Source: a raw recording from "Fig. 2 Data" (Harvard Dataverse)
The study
The authors measure how long fluorescent proteins take to mature in living cells. In this experiment (2014-02-16), three strains share an agarose microfluidic chip: mut1 and mut2 (inferred GFPmut1 and GFPmut2) and MG (inferred non-fluorescent MG1655 parent).

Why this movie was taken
It is one of 20 track crops from five fields, here track 2 of field 5, strain mut1. Live bacteria (inferred E. coli; promoter not recorded) sit in a track 100 µm long and 1.2 µm deep, with flow gutters inferred at its ends; M9-based medium, logged 34.5 (inferred °C), 40x objective. Top: phase contrast, cells dark. Bottom: GFP channel of the same place and time, brighter means more signal, including autofluorescence. 300 frames, one every 3 min (minutes inferred), 0 to 897 min; 0.099 µm per pixel. No stimulus or medium switch is recorded. Fluorescence is smoothed, with each frame's off-track background subtracted; contrast is fixed and shared across movies, without bleaching correction. Background glow may remain, and loose cells outside the track may be another strain.

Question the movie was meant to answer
How do growth, division and GFP-channel signal of cells in the track behave over time, and does the signal differ between cells or change?

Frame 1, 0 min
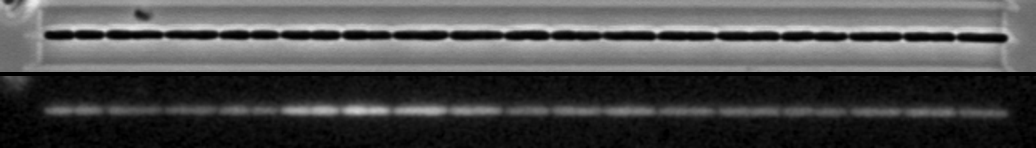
The system is a single file of rod-shaped bacteria, probably *E. coli* carrying GFPmut1, growing in a narrow agarose track. Each rod takes up nutrients diffusing through the gel, elongates by inserting new side wall, and divides at mid-cell. Because the walls permit growth only along the track, daughters stay neighbours, and new length must push the file outward until end cells spill into the presumed flow gutters. Order along the file should therefore record ancestry.

GFPmut1 must fold and then oxidise its chromophore before it glows, so the signal reports mature protein plus autofluorescence. In steady growth, synthesis and maturation balance dilution by growth and any bleaching. The movie will test whether growth and signal hold steady, and whether cells differ.

At the start the file already fills the track, with about twenty dark, phase-dense and apparently intact rods, roughly 3–6 µm long. Shallow notches and mixed lengths suggest unsynchronised division stages. GFP-channel signal fills the cells fairly evenly, as expected for a soluble protein, but one run of adjacent rods left of centre is clearly brighter than the rest. Their adjacency suggests relatives that inherited a larger GFP pool, though higher expression or chance loading order could also explain it. Growth rate cannot be judged from one frame.

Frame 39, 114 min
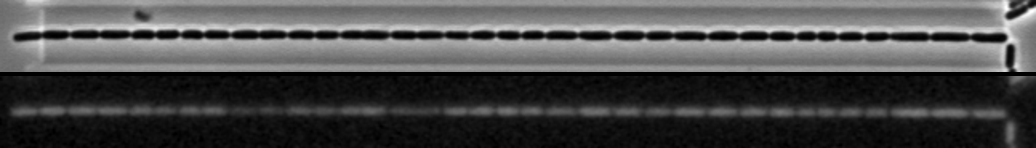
The file is growing quickly, doubling in length about every 33 min, and it exports about 94% of its new length through the left mouth. The flow is not strictly one-way. In the first 18 min the file also pushes rightward and loses about two end rods there. The right end then acts as the fixed base of a growing column until 105–108 min, when another end rod slips out and inner rods shift into its place. Elongation is fastest at first, doubling in about 29 min over the first half hour, and eases to about 37 min by 90–114 min, perhaps as cells adjust to the chip.

The brightest run reaches the left mouth by 18 min and is gone by 39 min. Expulsion removes it, while its excess falls about as fast as growth would dilute it. A dim run near the right end lengthens more than five-fold between 24 and 105 min. Its contrast deepens until about 78 min, so these relatives probably make less GFP as well as inheriting less; by 114 min brighter cells split it, so that memory is probably decaying. Whole-file signal falls by about a quarter.

Rod number swings from 21 to 29 (6 min), 21 (21 min), 27 (36 min), 23 (45 min) and 33 (87 and 114 min), while mean length falls from 4.6 to 2.9 µm. Partly synchronous divisions therefore ride on a shift to shorter rods.

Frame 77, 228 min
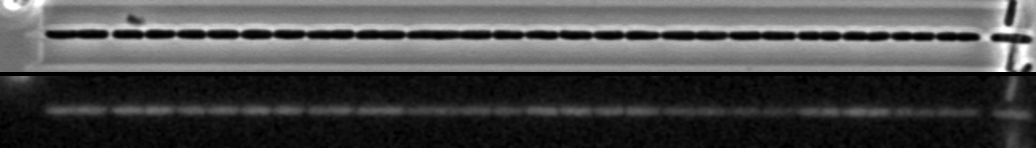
Growth stays steady with the column doubling about every 34 min, and the base now turns over one rod at a time. The right-hand end rod divides about every 40 min (near 120, 160 and 200 min), and after each division an outer rod slips out through the right mouth (147–150, 183–186 and 213–216 min). The base is therefore renewed from inner daughters, although about 96% of new length still leaves to the left. Cell number swings from 33 to 26 at 162 min, 29 at 192, 22 at 213 and 29 at 228, which fits partial synchrony between neighbouring relatives better than a lasting shift in size.

One short rod, about 2.5 µm at 132 min, stands out in GFP by about 141 min. It lengthens only about 1.35-fold in the next 36 min while the column doubles, yet its total GFP rises about 1.7-fold by 159 min, close to the pace of the file. Synthesis thus probably continued normally while slow growth diluted the protein less. It splits into two short bright daughters by about 180 min, and they leave through the left mouth by about 201 min.

After 213 min the end pair, brighter than its inner neighbours, leaves rightward in two steps; its second rod lies detached across the mouth at 228 min. Dimmer inner cells now form the base. Whole-file signal has fallen further, by about a fifth.

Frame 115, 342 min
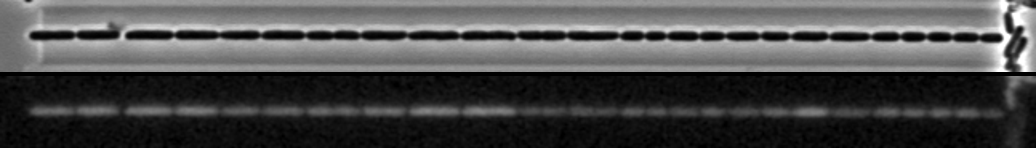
The column renews itself from a point about 15 µm inside its right-hand end and exports relatives through both mouths, about 85% of new length to the left. After losing its end pair, the file first grows rightward into the vacant space and reaches the mouth by about 240 min. Cells nearest that mouth then keep creeping out of it, while bright runs farther inside move left and stretch with a doubling time near 35 min. Over more than three doublings, nearly the whole present file should descend from only two or three rods that lay about 15–25 µm from the right mouth at 228 min, rather than from the end cells themselves.

Cell number swings from about 24 long rods at 246 min to 28 at 285, 27 at 303, about 34 short rods at 324 and 26 at 342. Peaks about one cycle apart support division synchrony among these close relatives.

GFP differences persist despite this shared ancestry. One rod about 18 µm from the right mouth now outshines its neighbours, although it was indistinguishable at 324 min. It has not divided since then, and its GFP has roughly doubled while it lengthened by about a third, so raised synthesis rather than uneven partitioning probably regenerates variation. Whole-file signal also recovers by about a quarter.

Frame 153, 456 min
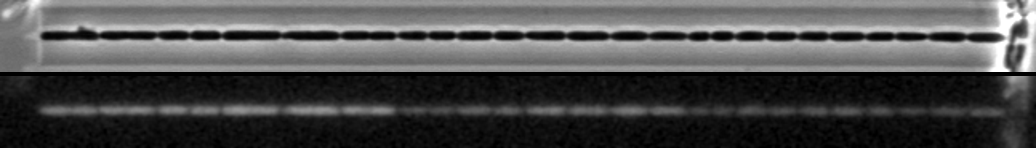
The bright rod founds a bright clan. By 450 min this single rod has given a run of about ten rods, roughly 39 µm long, that reaches the left mouth and keeps a sharp boundary against dimmer cells. The run lengthens about ten-fold in 108 min, a doubling time near 33 min, so a one-time GFP excess should have been diluted to roughly one-tenth. Instead its contrast grows, from about 1.4 to 1.9 times the other cells. These relatives therefore kept making more GFP for more than three generations, perhaps through a lasting expression state, with promoter or plasmid differences as other possibilities. This strengthens the idea of uneven expression and argues against partitioning.

The file as a whole doubles about every 35 min, slowest near 375–390 min (about 38 min), and exports nearly 90% of its new length leftward. The base keeps slipping one or two rods at a time: end rods separate into the right gutter at about 366, 381 and 405 min, and several are gone by 417 min, which slows the clan's retreat from that mouth although its own run keeps stretching. The base then holds until another end rod leaves at 450–453 min.

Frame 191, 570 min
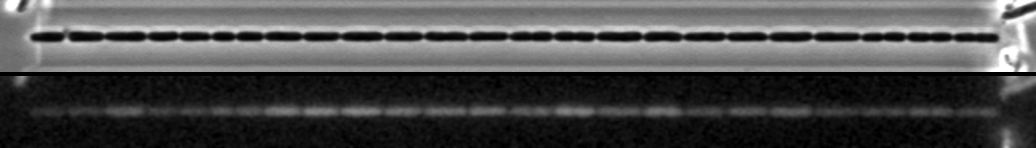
The file keeps growing, doubling about every 32 min, but now exports cells through both mouths, about two-thirds to the left, so its fixed point lies well inside. Between 456 and 480 min the file moves rightward near that mouth and loses about two or three base cells there. Half the bright clan has left through the left mouth by 474 min, and it is essentially gone by about 489 min.

New bright cells then appear. A pair right of centre, no brighter than the file at 501 min, is about 1.6 times brighter by 510 min; as it becomes four by 528 min its contrast keeps growing. Its signal rises about four-fold from 492 to 519 min while its length not quite doubles, so synthesis probably increased. A second bright rod near the base likewise brightens and divides. Its pair becomes the end pair at 531 min after dimmer cells beyond it leave, and is expelled through the right mouth between 534 and 540 min. Position therefore decides which lineages persist, whatever their GFP level.

From about 555 min leftward flow falters, and by 564–570 min nearly all movement is rightward. The left-hand end rod has stopped advancing and sits lodged in its mouth, with a small particle at the cleft behind it, so blockage there probably forces new length the other way. Growth shows no slowing.

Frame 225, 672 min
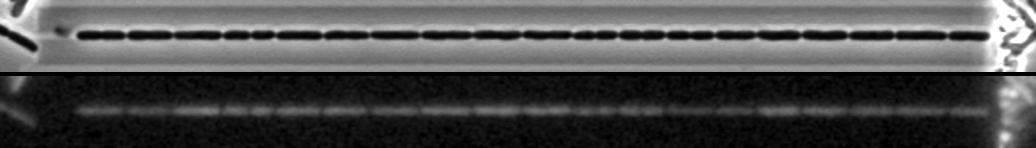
The file behaves as a growing line with a wandering fixed point, and the gutters take whatever lies far from it. Until 582 min the left-hand end rod stays lodged in its mouth, the base lies at that end and export is almost entirely rightward; three bright rods left of centre become six short ones and shift right. The lodged rod is gone by 585 min and leftward flow resumes at once, which supports a blocked mouth rather than any change in growth as the cause. By 603 min the fixed point is right of centre and both mouths export. By 672 min it is close to the right mouth again.

Growth continues throughout: runs traced between two interior borders lengthen nearly 1.5-fold per 18 min, a doubling time of about 32–33 min.

Near the fixed point, one dim rod at 603 min becomes two and then four by 654 min beside a multiplying bright pair. Their border survives two rounds of division and about one and a half doublings in length at similar growth, supporting lasting expression differences over uneven dilution. By 672 min the mosaic looks softer, so much of this variation is probably fading, although the dim run is still distinct.

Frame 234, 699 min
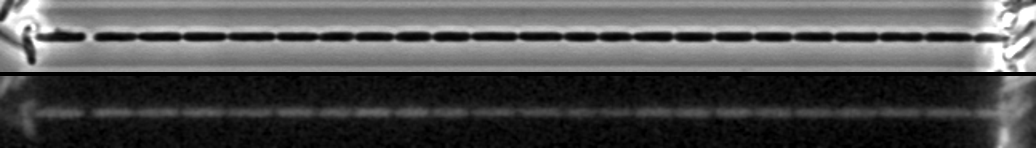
The relatives pass through another partly synchronous wave of division. Long, notched rods at 672 min give way to shorter ones, and the count rises from about 24 to 30 by 684 min. Few then divide, and export lowers the count to about 23 by 699 min, while mean length goes from 3.1 to 4.2 µm. The lengthening of undivided rods and the stretch of interior runs both imply a doubling time near 33 min, so growth is steady.

The fixed point lies just inside the right mouth, so over 90% of export is leftward. The leftmost rods leave in steps: an end rod detaches by 681 min and is gone at the next view, and a new one detaches at 699 min, probably pulled away by gutter flow.

The dim run remains distinct at 684 min, so its GFP memory has lasted several divisions, but its contrast weakens by 699 min. The spread of GFP among rods falls to about half its value at 645 min, and whole-file signal declines by about a tenth. Expression levels are probably converging, since the cells remain equally sharp.

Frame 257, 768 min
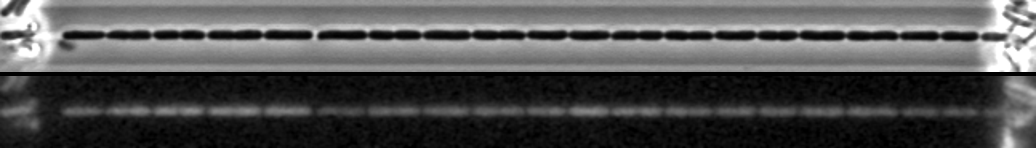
The file enters another round of GFP divergence while its relatives keep dividing in waves. A bright pair stands out right of centre at 711 min, although its parent rod was not distinct at 699 min. It becomes four by about 747 min. Between 711 and 747 min its run lengthens about 2.3-fold while its total mature GFP rises about three-fold, so synthesis was raised, probably by a burst of expression rather than unequal partitioning. Contrast peaks at about 2.6 times the other cells near 723–735 min. After about 740 min the excess stops increasing and contrast falls as growth dilutes it, so the burst was probably brief. By 768 min the clan forms part of the bright left-hand run, with a sharp border against dimmer cells on its right. Whole-file signal recovers by nearly half from its low near 705 min.

Division peaks near 711–717 and 744–750 min, with about 30 rods each time and just over 20 between them. That spacing and the clan's stretch fit a doubling time near 31 min, slightly faster than before.

About three-quarters of export is leftward. The border's distance from the right mouth grows unusually slowly from 723 to 744 min, so the base probably also lost cells rightward.

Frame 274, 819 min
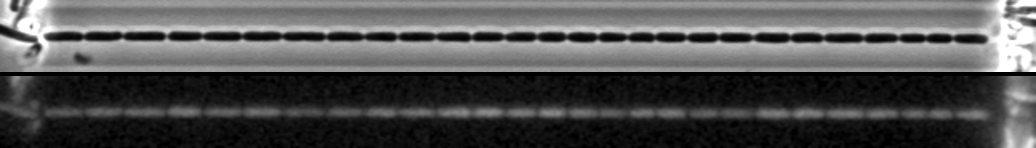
The file now divides on a regular clock. Counts peak at about 31 rods at 777 and 810 min and fall to about 24 between, which extends the two preceding peaks to four waves spaced about 33 min apart. Elongation keeps the same pace, with the file doubling about every 32 min. One bright rod right of centre at 768 min becomes a pair by 777 min and is dividing into four by 810 min. Its run lengthens about 1.75-fold in those 33 min, so it grows a little slower than the file.

Its GFP contrast softens over that generation, as expected if growth dilutes an inherited excess. The older bright run leaves through the left mouth by about 792 min, and the new clan follows by 819 min, leaving a mild mosaic with no outlier.

Export remains mostly leftward, but single end rods leave rightward between 768 and 777 and between 804 and 810 min. The clan moves away from that mouth more slowly in those same intervals, so the base probably slips in steps.

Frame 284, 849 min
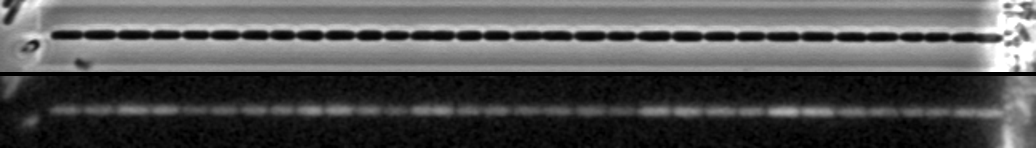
The column keeps its regular clock while another bright lineage emerges. A rod near the right-hand base, hardly distinct at 819 min, is the brightest cell by about 834 min and has split into two bright daughters by 840 min. Its lineage lengthens about 1.75-fold by 849 min, yet its contrast rises, so its mature GFP has probably about doubled or more. Dilution or unequal partitioning would not do this, so synthesis has probably increased, perhaps after an expression burst.

Division across the file peaks near 840 min with just over 30 rods, extending the roughly 33 min wave. The bright lineage's stretch gives a similar doubling time of about 35 min.

Export remains mostly leftward, with end pairs separating by 825 and 843 min and gone at the next view. The right-hand end rod also disappears between 840 and 843 min, and inner cells then extend into its place, supporting a base that slips in steps.

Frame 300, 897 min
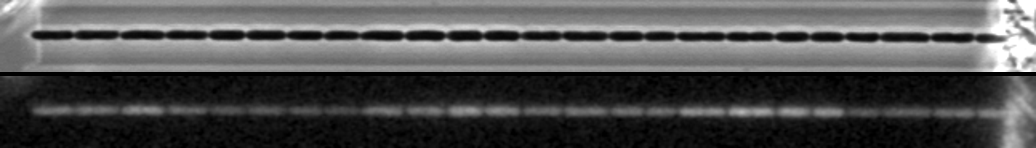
The file ends the movie still in steady growth, and the bright lineage now straddles the fixed point that lets a lineage persist. Its two rods become four by 873 min and the run lengthens about 2.5-fold by 897 min, a doubling time near 35 min. A second bright clan to its left stretches at nearly the same rate, so GFP level has no visible growth cost here.

The bright lineage's contrast holds or rises until about 873–879 min, at roughly twice the other cells, although its run has grown by more than half, so synthesis probably stayed raised until then. It then softens about as fast as growth alone would dilute the excess, which suggests that synthesis has returned near the file's ordinary rate. In the second clan the right-hand descendants stay brighter than the left, so relatives are diverging again.

Division peaks around 873–882 min with about 31 rods, extending the roughly 35 min wave, then the count falls to about 24 as rods elongate.

Both mouths export. Right-hand end rods leave in steps, with a gap at 873 min and probably two rods gone between 882 and 888 min. From then the clan's two borders move apart in opposite directions, placing the fixed point inside it.

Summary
The file is a one-dimensional growing colony. Rods elongate along the track, divide at mid-cell and push their neighbours toward the mouths, so cells near a point of no net movement persist while the rest are exported. About twenty rods already fill the track at 0 min. Roughly 83% of all new length leaves to the left, but the right-hand base slips a rod or two at a time throughout (for example at 105, 147, 183, 213, 381 and 450 min). Flow reverses from about 555 to 585 min while a rod sits lodged in the left mouth, and the fixed point lies inside a bright clan by 897 min. Growth never stops: the doubling time averages 33 min, about 29 min in the first half hour and mostly 31–37 min afterwards, apart from about 38 min near 380 min. Counts swing between about 20 and 34 as relatives divide in partly synchronous waves, clearest from 684 to 882 min. GFP-bright lineages arise repeatedly (342–450, 501–555, 705–740 and 819–879 min), keep or raise their contrast while they multiply, then soften or leave. Inheritance, dilution and renewed synthesis together probably maintain this mosaic.

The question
The movie answers clearly for growth and division: both continue for 897 min, with cell number limited by export rather than arrest. It also shows that GFP-channel signal differs between cells, in runs of relatives, and changes within lineages (711–747 and 819–849 min). Whole-file signal wanders: it falls by about 40% in the first four hours, recovers by 450 min, dips near 540 and 705 min and ends near its starting level. Parent-strain cells without GFP in another track give a steady background of only about 15–25% of this signal, and a second GFPmut1 track in the same field drifts differently. Bleaching or lamp drift is therefore unlikely to explain the swings; the few founders of each new file probably set its mean. The movie does not give GFPmut1's maturation time: without a recorded block of protein synthesis, maturation cannot be separated from production and dilution.

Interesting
1. GFP expression may have multigenerational memory. The clan founded at 342 min grew ten-fold in length while its contrast rose, when dilution alone should leave about one-tenth of an initial excess. By contrast, the 711 min clan gained its excess in about half an hour and then diluted it. I am fairly confident that synthesis stayed raised in the first and pulsed in the second, but not why; promoter state or plasmid copy number could differ. Lineage-resolved production rates, with a second-colour reporter and a chromosomal construct, would test this.

2. Division waves recur about every 30–35 min. Similar waves in a second GFPmut1 track and a parent track, without a fixed phase between the two GFPmut1 tracks, favour synchrony through recent common ancestry over a rhythm in the shared medium. I am moderately confident. Comparing cousin correlations across all tracks would test it.

3. Position appears to decide which lineages survive. Bright clans were exported despite growing about as fast as their neighbours. Followed backwards, any whole file converges on one or two rods about 150 min earlier, and the final file on about one rod, roughly 10 µm from the right mouth at 0 min. Models of one-dimensional open channels likewise expel cells at the ends and make takeover depend strongly on starting position (PMC10718426). I am confident about export, less about neutrality. Barcoded or two-colour mixtures, with tracked growth rates, would test it.

